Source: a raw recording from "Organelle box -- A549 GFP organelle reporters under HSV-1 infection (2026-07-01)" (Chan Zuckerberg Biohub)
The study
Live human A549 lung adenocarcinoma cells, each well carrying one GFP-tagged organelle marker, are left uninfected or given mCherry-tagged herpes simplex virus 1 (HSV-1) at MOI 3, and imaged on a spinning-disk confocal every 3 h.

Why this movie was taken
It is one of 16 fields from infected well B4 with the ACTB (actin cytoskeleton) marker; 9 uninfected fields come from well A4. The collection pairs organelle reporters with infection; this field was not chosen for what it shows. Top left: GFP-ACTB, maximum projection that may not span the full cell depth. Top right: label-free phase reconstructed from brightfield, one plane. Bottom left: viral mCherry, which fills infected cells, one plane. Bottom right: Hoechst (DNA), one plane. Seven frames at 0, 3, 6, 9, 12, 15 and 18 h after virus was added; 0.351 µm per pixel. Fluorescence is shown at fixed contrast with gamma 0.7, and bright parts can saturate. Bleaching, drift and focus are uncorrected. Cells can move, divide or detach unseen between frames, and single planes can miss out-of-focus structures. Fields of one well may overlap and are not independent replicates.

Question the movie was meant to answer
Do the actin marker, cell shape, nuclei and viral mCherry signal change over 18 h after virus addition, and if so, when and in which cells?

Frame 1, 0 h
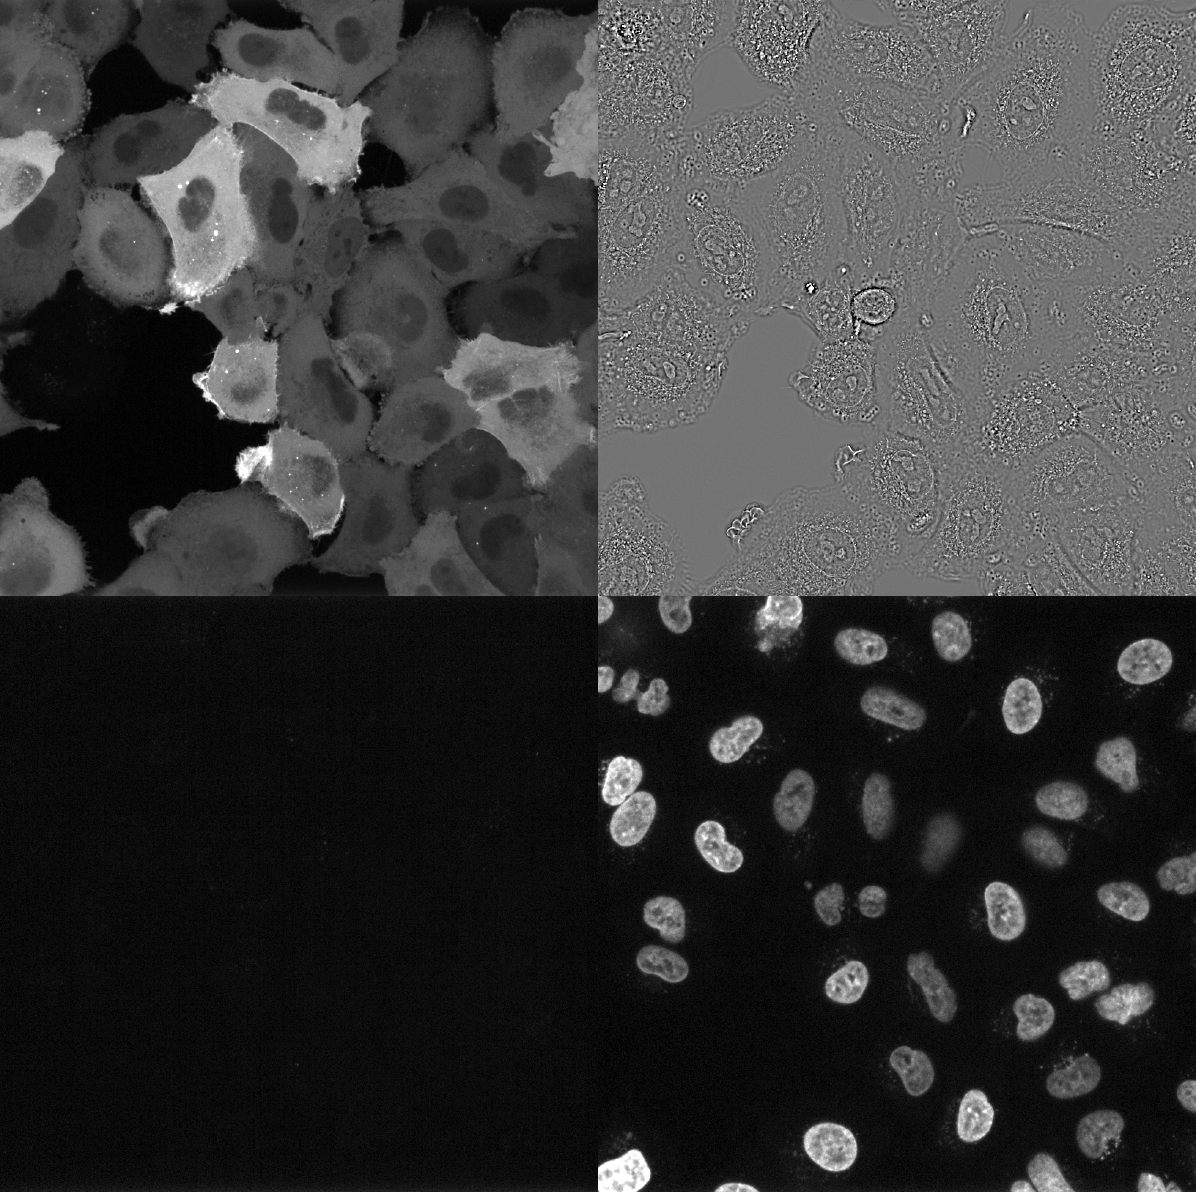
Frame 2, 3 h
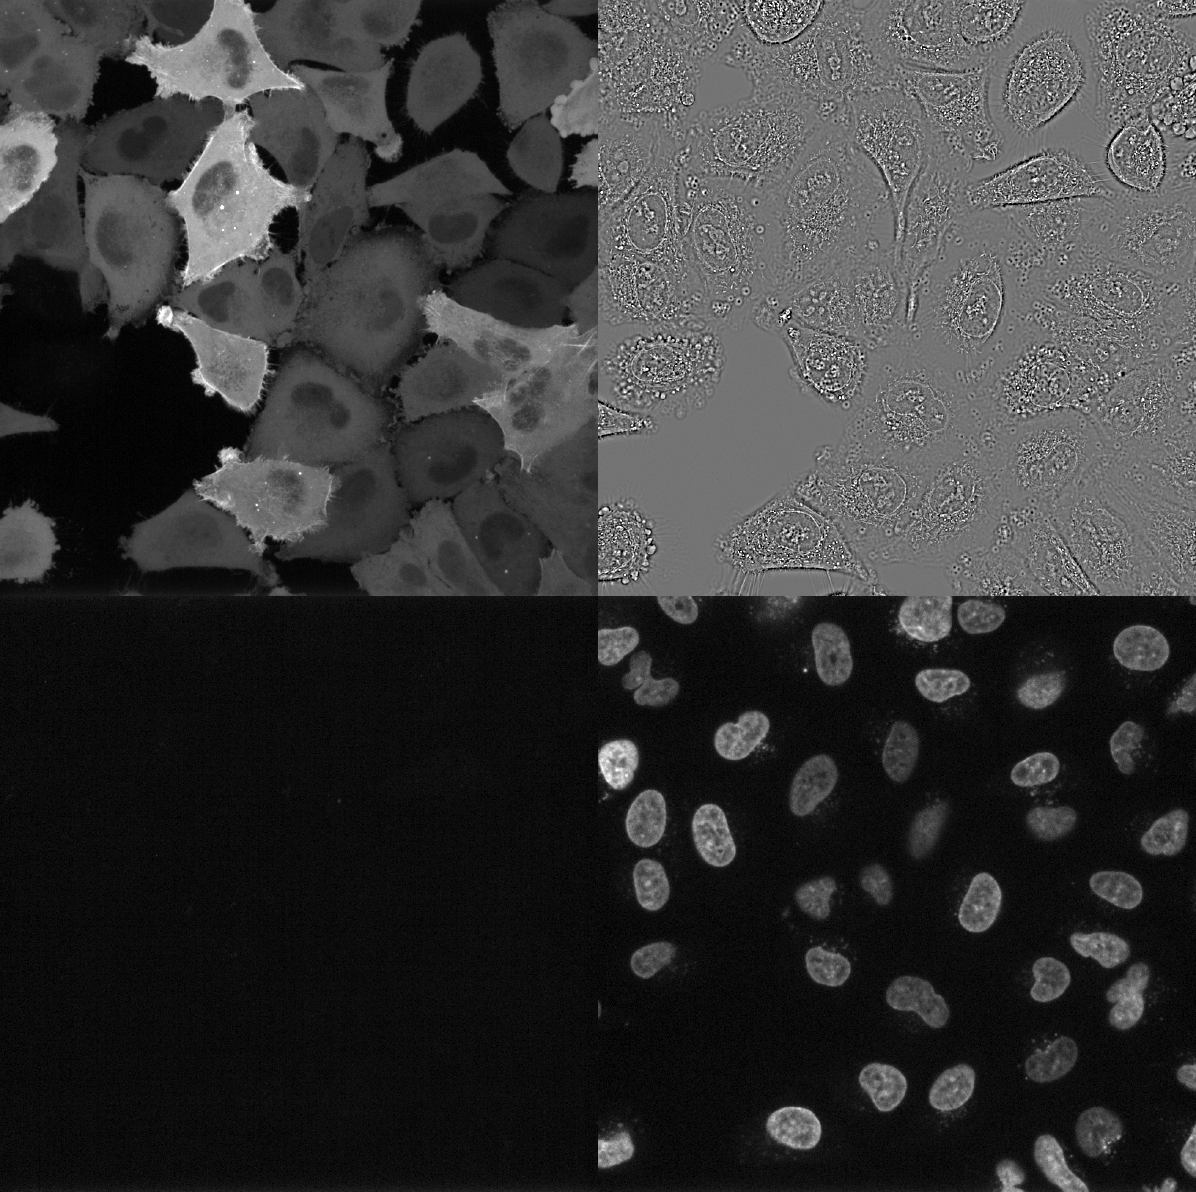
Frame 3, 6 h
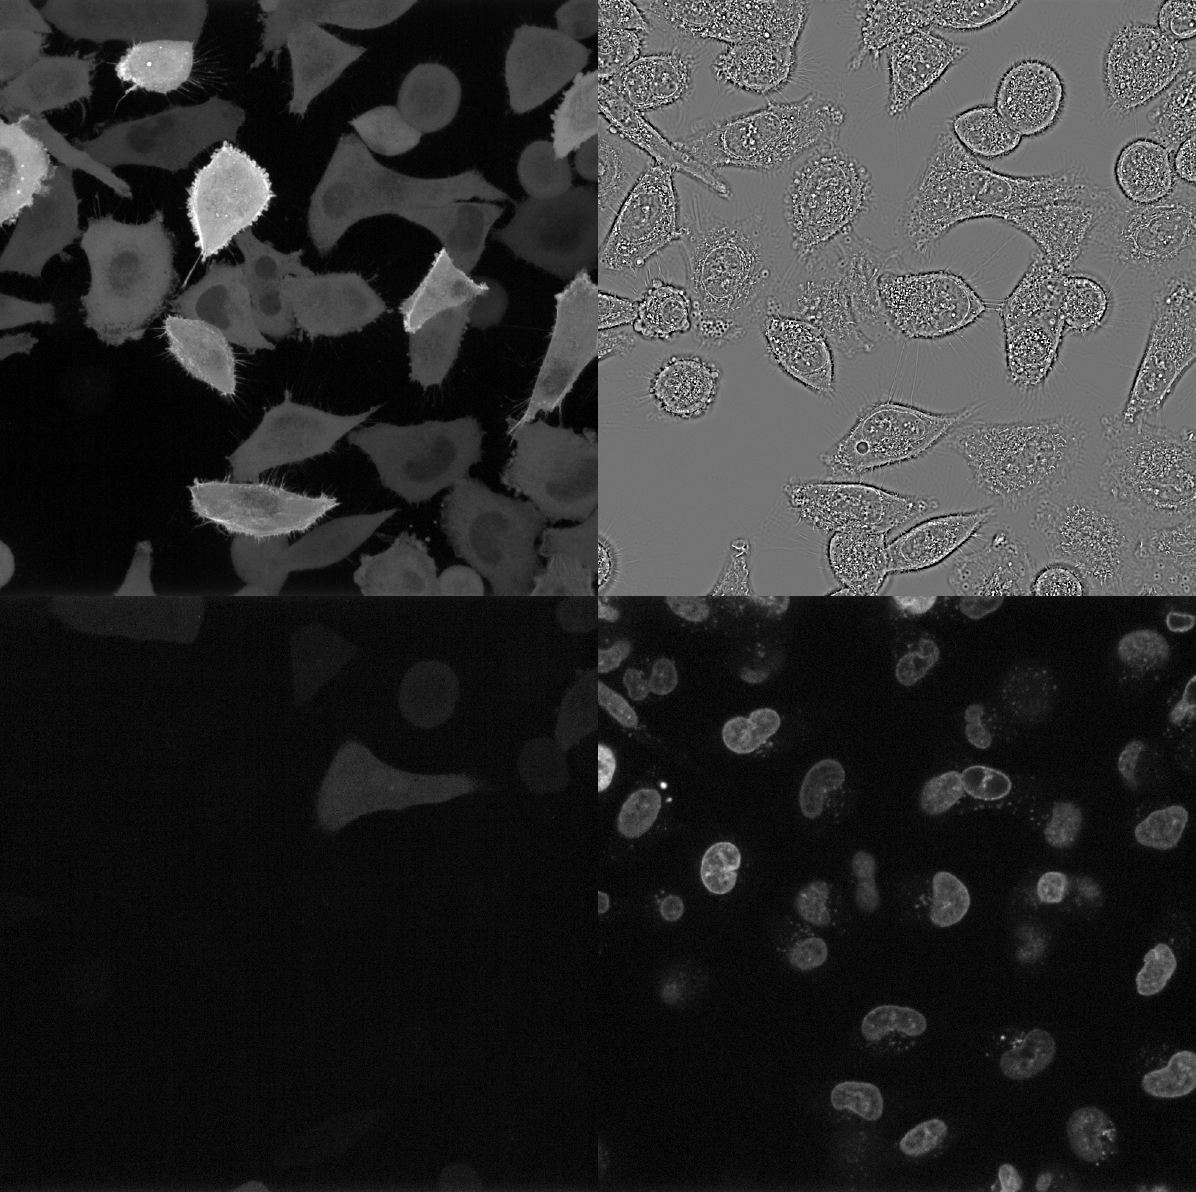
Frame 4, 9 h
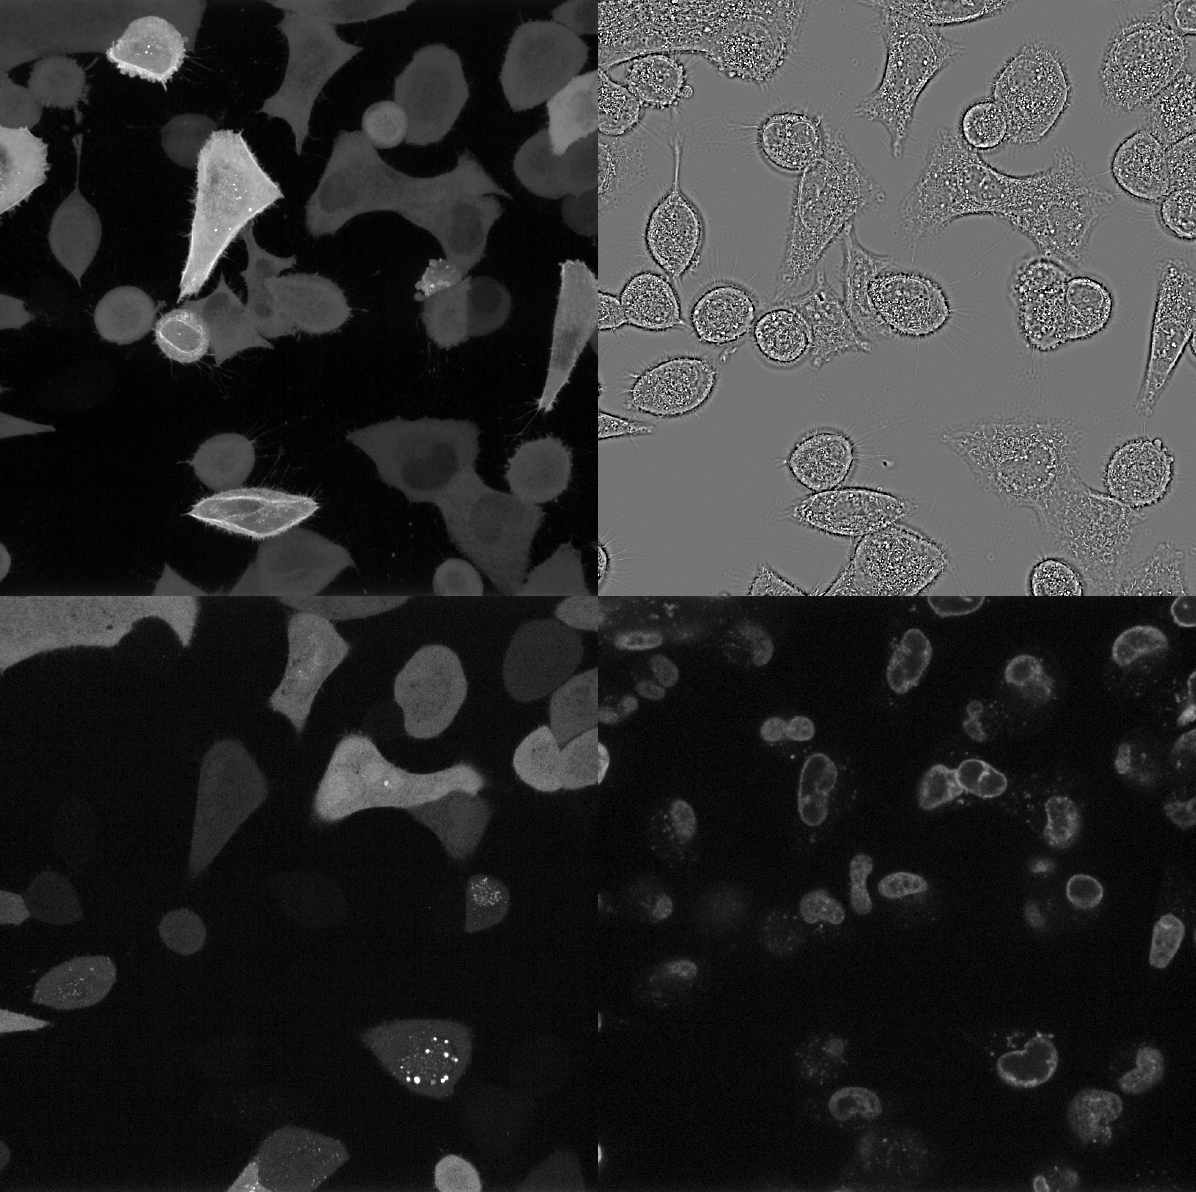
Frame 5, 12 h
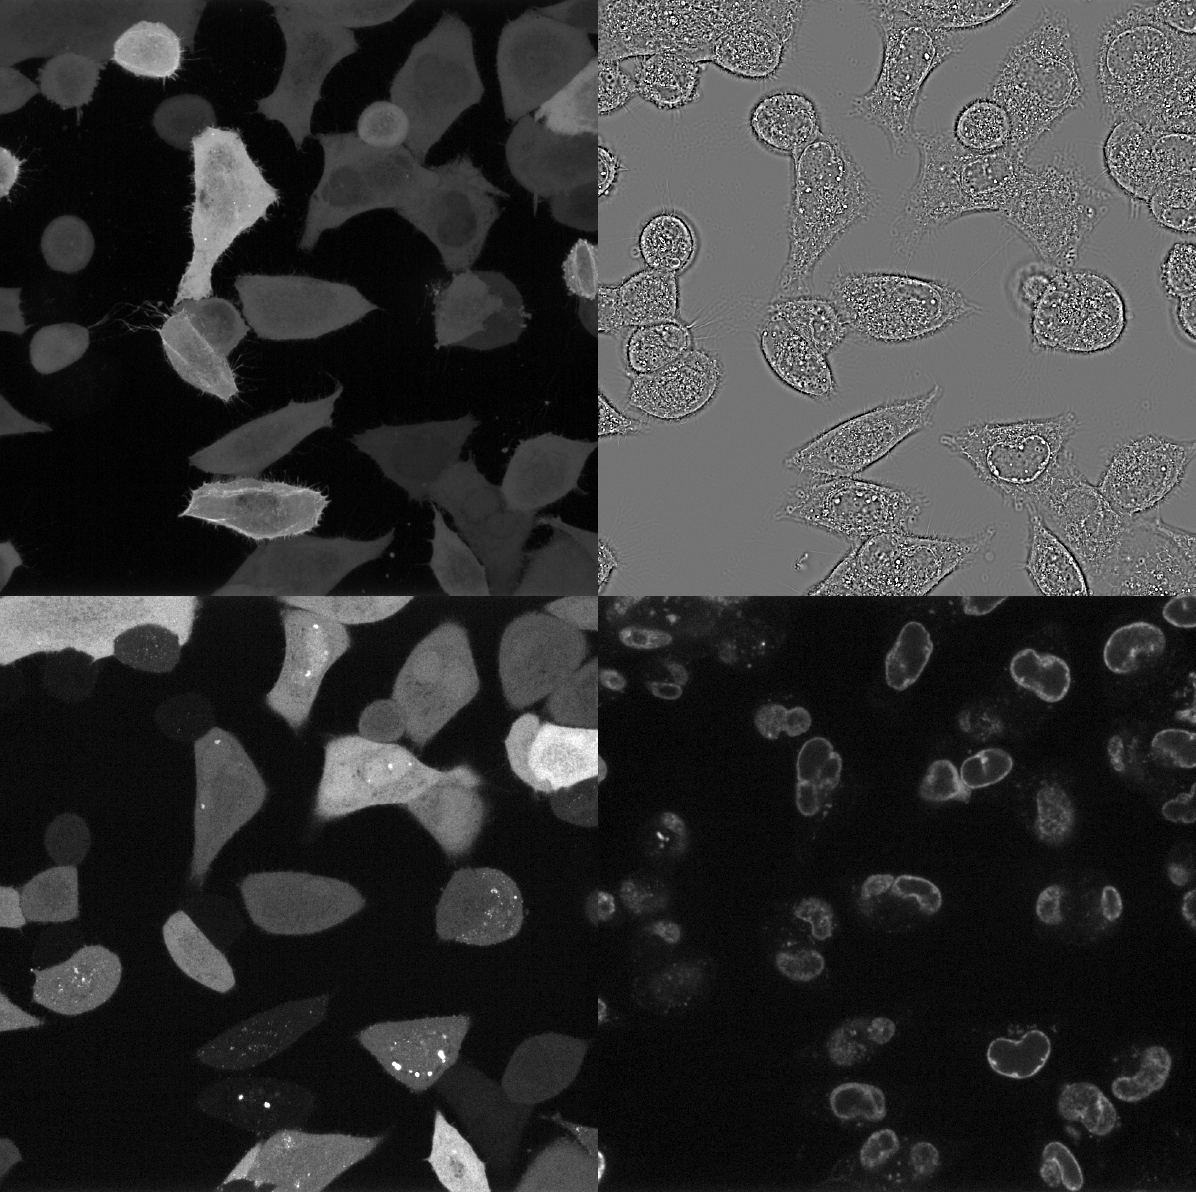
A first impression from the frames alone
Cells contract before viral mCherry is clear, then several re-spread as infection advances. Frames: margins retract at 3 h and most cells are compact, spiky or rounded by 6-9 h, when many have no or faint mCherry. At 12-15 h several rebuild polygons or spindles while mCherry and nuclear rims increase, and some then contract again. Known: HSV-1 entry and early proteins alter actin and Rho signalling, but rounding is usually described as progressive. Inference: an early, transient phase of contractility or adhesion loss may be separate from later cytopathic rounding. The earlier notes say uninfected fields spread over the same period and a second infected field contracts on the same schedule, but only one well of each kind was compared, so a stress confined to the well remains possible.

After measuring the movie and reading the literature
Infected cells shrink early; a few flatten again
After herpes simplex virus was added, most lung cells in four filmed fields of one well pulled in between 3 and 9 hours, often before the viral colour was visible, and a few clearly flattened again later.

Two needed tests cannot be run here: a mock or inactivated inoculum, and replicate wells. A third, a count of re-spreading cells against an uninfected background, was run and did not clearly support the claim: 19 of 66 infected cells grew more than 1.3-fold from 9 to 15 h, 9 shrank as much, and 5 of 32 uninfected cells passed the same growth test.

What is firmly seen is contraction. Cover in the main field goes from 84 % at 0 h to 81, 57 and 45 % at 3, 6 and 9 h, and three other infected fields end at 43-46 %. Nuclear number holds, so cells mainly shrink. From 3 to 6 h, 46 of 71 linked infected cells lost over a fifth of their area, against 4 of 23 uninfected. Two uninfected fields spread to fill their gaps. The proposed 3 h start is weak.

Contraction usually precedes visible mCherry: 23 of 37 cells without clear mCherry at 6 h had already contracted, 14 had not. Since 98-100 % of cells are positive by 18 h, these are best read as infected cells whose reporter is late, not as evidence for a phase before viral gene expression.

Infection is the likelier cause than well stress. In 16 of 20 neighbouring pairs the cell in more open space at 6 h was later brighter, and the correlation has the same sign in all four fields. But it is significant after correction for position in only two, and a cell's own area ratio is not a significant predictor.

Recovery is small. GFP cover regains 7-17 % of what was lost by 15 h; the phase mask changes by +3.1, +3.2, +1.5 and -0.4 points from 9 to 15 h. Two cells, one in the main field and one in B_4_10, plainly go from compact to spread in both GFP and phase. They show that re-flattening happens, not how often. The GFP projection and thresholding could exaggerate regain but not create the contraction, which the separate phase plane shows.

The record has no paper. The nearest paper opened, PMC6249643, reports shrinkage then recovery for vaccinia and HSV-1 CPE in HeLa from 8-10 h without volume oscillations, with no HSV-1 sampling between 0 and 8 h. PMC13431605 reports HSV-1 F-actin rising at 6 h then falling. What remains new is the 3-9 h area course relative to reporter onset in A549 cells and rare-to-uncounted re-flattening. Mechanism (Rho, adhesion, contractility) is untested. I would call this early cytopathic contraction with a slow reporter, and leave a distinct recovery phase unproven.

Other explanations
1. Stress confined to the well or carried by the inoculum (about 17 %). For: single well, no mock inoculum recorded, own area ratio not linked to later mCherry. Against: contraction uneven between neighbours and 16 of 20 pairs follow later mCherry; little change at 3 h. The deciding test (mock and inactivated inoculum, replicate wells) cannot be run here.
2. Light or dye toxicity (about 3 %). Against: controls with the same channels spread and divide.
3. Entry or virion-protein signalling before viral gene expression (about 15 %, a subset of infection-driven). Against: cover hardly moves by 3 h. Not separable without inactivated virus.
4. Reporter delay accounts for contraction preceding mCherry (about 85 %, compatible with the best explanation): the order then says nothing about a pre-expression phase.
5. Re-spreading counts reflect segmentation or linking errors or cell movement. Largely viable for counts: 19 of 66 infected against 5 of 32 uninfected pass the same test. It does not explain the individually visible cells.

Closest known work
Nearest opened: PMC6249643 (passages), label-free live imaging. Vaccinia gives early shrinkage then recovery, and earlier vaccinia work is cited for early rounding and late flattening; HSV-1-GFP in HeLa gives CPE from 8-10 h, and its abstract says no volume oscillations for HSV-1. Same: virus-driven contraction followed by recovery. Differs: virus, cell type, volume rather than spread area; the HSV-1 series was sampled at 0 and 8-16 h, so 3-6 h was not covered. What is left as new: the 3-9 h area time course in HSV-1-infected A549 cells relative to reporter onset, plus isolated re-flattening.
PMC13431605 (opened, passages): HSV-1 F-actin in N2A cells up 47 % at 6 hpi and down by 12-24 hpi, US3-dependent. Similar timing of an actin switch; no cell area or re-spreading.
PMC5850386 (opened, passages): review; entry RhoA/Cdc42, myosin IIA, US3 stress-fibre loss; KSHV-TK contraction pathway reported as not conserved in HSV-1. No transient contraction in passages read.
PMC10385634 (opened, passages): ICP4-linked Rap1b membrane remodelling in corneal cells; no contraction and recovery in passages read.
PMC8500954: abstract opening only, cytoskeletal changes in HSV-1-infected trabecular cells.

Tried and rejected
Nuclear rim/core Hoechst ratio as an infection clock: too insensitive at 3-9 h. Hoechst at 3 or 6 h as predictor of mCherry: not significant. Isolated-blob matching: too few blobs. First per-cell regain figure (67 % regaining >30 % from the minimum): rejected, since choosing minimum and maximum inflates noise; replaced by the fixed 9 -> 15 h test with uninfected comparison, which is not clearly above noise. Onset groups in a check included edge cells and were repeated without them. ARTEFACTS: the GFP maximum projection could change outlines slightly if its depth misses part of a cell, but the separate phase plane shows the same contraction. Grey thresholds and GFP fading were checked with three thresholds and phase masks; regain is smaller in phase, so GFP may overstate it. Single-plane mCherry looks denser in thick, rounded cells and Hoechst dims with focus. Frame shifts of up to about 17 px occur at 0-3 h and <=6 px later. Three-hour sampling and linking losses could miss transient shapes and mobile cells. One search could not be run.

